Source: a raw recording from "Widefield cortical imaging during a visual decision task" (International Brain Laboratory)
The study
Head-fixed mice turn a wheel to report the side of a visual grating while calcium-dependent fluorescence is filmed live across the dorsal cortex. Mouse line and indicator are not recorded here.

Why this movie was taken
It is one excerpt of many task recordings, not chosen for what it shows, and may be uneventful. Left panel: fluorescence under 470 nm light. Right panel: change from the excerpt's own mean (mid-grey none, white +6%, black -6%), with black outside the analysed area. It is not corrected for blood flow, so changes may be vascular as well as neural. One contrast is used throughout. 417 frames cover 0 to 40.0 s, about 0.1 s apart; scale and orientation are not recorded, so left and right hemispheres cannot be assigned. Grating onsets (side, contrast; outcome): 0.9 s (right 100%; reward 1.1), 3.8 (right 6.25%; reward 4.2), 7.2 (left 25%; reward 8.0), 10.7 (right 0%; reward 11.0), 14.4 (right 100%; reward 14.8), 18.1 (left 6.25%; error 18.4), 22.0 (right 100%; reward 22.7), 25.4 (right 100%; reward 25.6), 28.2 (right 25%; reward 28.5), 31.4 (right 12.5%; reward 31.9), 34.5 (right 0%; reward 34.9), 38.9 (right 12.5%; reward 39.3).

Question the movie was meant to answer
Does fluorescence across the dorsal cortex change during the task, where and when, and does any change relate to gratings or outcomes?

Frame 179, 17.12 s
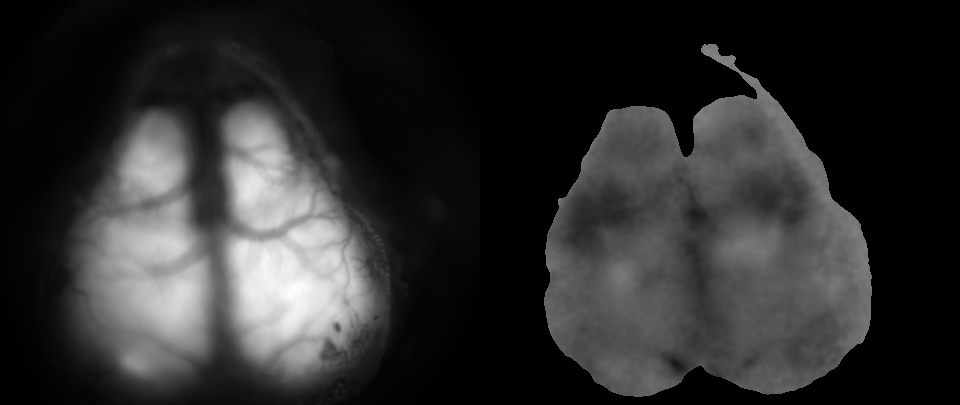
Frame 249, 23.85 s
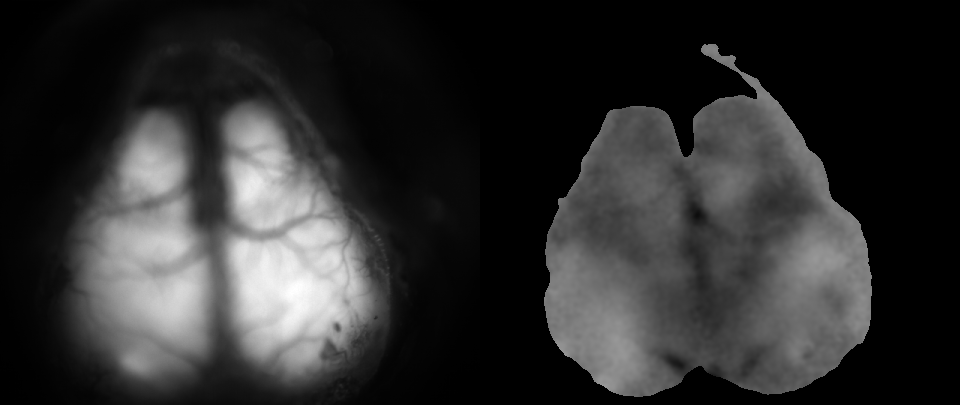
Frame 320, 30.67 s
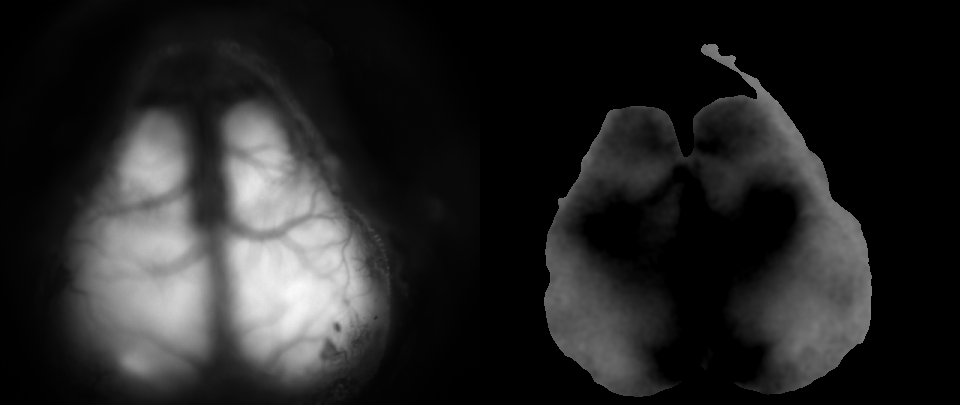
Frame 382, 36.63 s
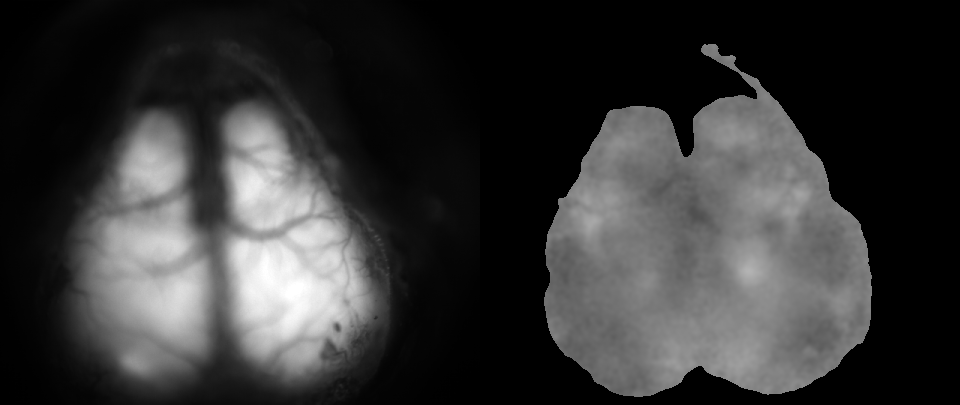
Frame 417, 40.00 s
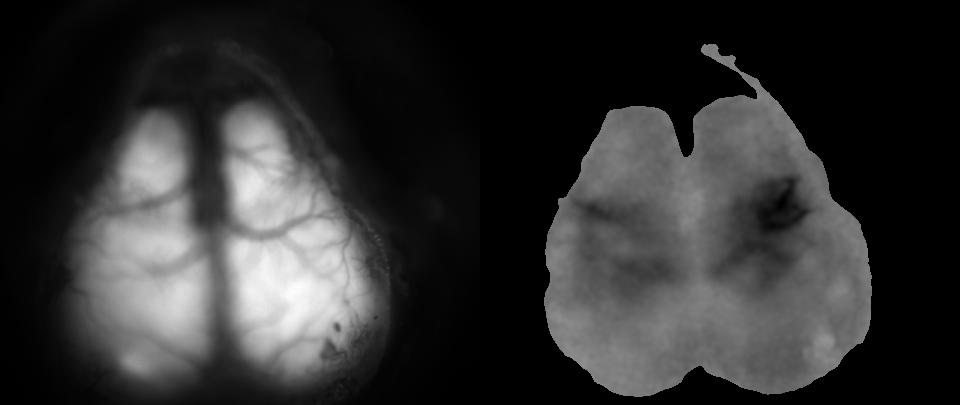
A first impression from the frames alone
Retrosplenial cortex on both sides recovers from a deep low within a single frame. Seen: at 30.67 s a wide, mirror-symmetric low flanks the posterior sinus. At 30.77 s most of that cortex is back near the surrounding level, while the sinus and the anterolateral lows stay dark. A smaller case occurs at 23.85-23.94 s: the posterior medial low lightens while the anterolateral areas get slightly darker, so a uniform light change cannot explain it. Known: blood volume changes over hundreds of milliseconds or more, whereas a synchronous burst of firing can brighten an indicator within about 0.1 s. Inference: a shared pause in retrosplenial firing ends in a synchronous rebound. A one-frame shift of the brain in depth is the main rival.

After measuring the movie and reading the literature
Brief twin dips in fluorescence beside posterior midline
In three of four mice filmed during a visual task, a patch of cortex on both sides of the rear midline sometimes dims for about a fifth of a second while the rest of the cortex barely changes, but blood flow or movement has not been ruled out as the cause.

No calcium-independent channel, depth-motion measure, behaviour video or electrophysiology is available, so the cause of this event cannot be tested. What follows separates what is seen from what is inferred.

Seen: between frames 320 and 321 cortex on both sides of the posterior midline, retrosplenial (RSC) by position, brightens by 2.2-2.5% while anterolateral, frontal and posterolateral cortex change by about 0.3% or less. But the region had been near baseline at frame 317. It fell to -5.5% within three frames, as sharply as it returned, and fall and rise maps mirror each other (r=-0.92). It is a brief dip, not release from a lasting low. The displayed panel clips at -6% and makes the recovery look more sudden. The sinus brightens too. The step is not exceptional: 98% of phase-randomised surrogates contain one as large.

The dip repeats. An RSC-shaped component separates from sinus and vessels in 3 of 4 mice; the fourth is uninformative. In those three, 41 of 107 dips pass a screen requiring little change in the sinus and other cortex. The other 66 do not, mostly because the sinus moves as well, and the flagged frame 320 is narrowly among them. Frame 249 passes. The same screen gives only 0-5 dips for each other cortical component. A bias towards dips over bumps is weak: 41 against 27, p=0.11; skew differs from surrogates in two of three movies. No relation to outcomes or gratings was detected.

Artefacts: no in-plane shift accompanies dips. Shift and defocus templates explain 15-19% of the main event's maps, and the 320-321 map does not resemble the vascular jump at frame 325. However, the next step, 321-322, is largely vascular-patterned. Resampling or averaging during excerpting could alter one-frame steepness but not produce an RSC-only change.

Inference: a brief bilateral loss of RSC activity is the likeliest cause (55%), venous volume change second (25%), depth motion third (15%). A synchronous rebound burst is not supported: recoveries show no consistent overshoot.

Nearest known: fast voltage deactivation strongest in agranular RSC after awake ripples (PMC9876570), although calcium there was mixed; also bilateral midline-weighted ongoing fluctuations during a visual task (PMC6510533). What remains new is modest: single, RSC-selective dips in uncorrected calcium fluorescence in three task-performing mice, cause open.

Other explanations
1. Uncorrected venous or midline blood-volume change, 25%. For: 66 of 107 dips fail the full screen, mostly through the sinus; sinus/vessel components show the most frequent fast dips (43-52 per movie); main 116, 244 and FD_14 276 look vessel-shaped; 322-321 is vascular-patterned. Against: 41 dips with little sinus change; 321-320 map uncorrelated with the vascular map; light scattered from RSC can also move the dark sinus ROI (inference).
2. Axial motion or tilt, 15%. For: not measurable here; templates explain 15-19% of the maps. Against: no in-plane shift at dips, no vessel-edge pattern, mirror-symmetric areal shape.
3. Projection, excerpting, display or flicker, 5%. Clipping at -6% exaggerates the jump; frames about 0.096 s apart drawn from a recording that may be 15 Hz (for the IBL dataset) may be resampled or averaged, blurring or sharpening apparent one-frame steps. These would act on all cortex, so they cannot make an RSC-only change.
4. Within the neural account: ripple-linked suppression, movement/lick-linked suppression, or ordinary symmetric RSC fluctuation. Not separable here; the weak dip bias keeps the last open.

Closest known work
NEAREST, opened by passages: PMC9876570, awake mice, widefield voltage: fast deactivation strongest in agranular RSC, dark posterior-medial area 100 ms after hippocampal ripples. Same: place, sign, time scale. Differs: voltage, ripple-triggered averages; glutamate rose and two-photon calcium gave equal elevated and suppressed groups, so a net calcium dip is not predicted.
PMC6510533 (opened by passages): bilateral ongoing voltage/calcium fluctuations in a visual task, strongest near the midline, no effect on reports. Same: bilateral and medial. Differs: no isolated RSC dips in the passages read.
PMC12894671 (opened by passages): 5-Hz voltage oscillations in V1 and RSC; here posterolateral cortex hardly moves and no narrow rhythm was found.
PMC7181800 (opened by passages): ripple-coupled granular RSC activity, electrodes.
PMC13313688 (opened by passages): RSC in a context task; no brief dips in passages read.
PMC7096182 (search summary only): largest ripple-related modulation is in RSC.
LEFT AS NEW: single-event, RSC-selective dips in uncorrected calcium fluorescence during a decision task; cause open.

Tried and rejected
Shift/defocus explains only 7-19% of event maps. Duplicate frames: none. Clipping: exaggerates, does not create. Rebound overshoot: none consistent. Exceptional step size: rejected by surrogates. Task locking: none detected. Narrow rhythm: broad spectrum below about 2.5 Hz. Regression residual of RSC: trial-shaped leftovers, replaced by local high-pass and unsupervised components. A check's script stopped after drawing maps; its ROI part was redone in a check. Frame-difference autocorrelation did not show alternating resampling (lags 1-2: 0.14, 0.12), but this cannot exclude resampling. The RSC ROI was defined from the same movies in which dips were counted. FD_21: dips are midline/vessel-shaped.

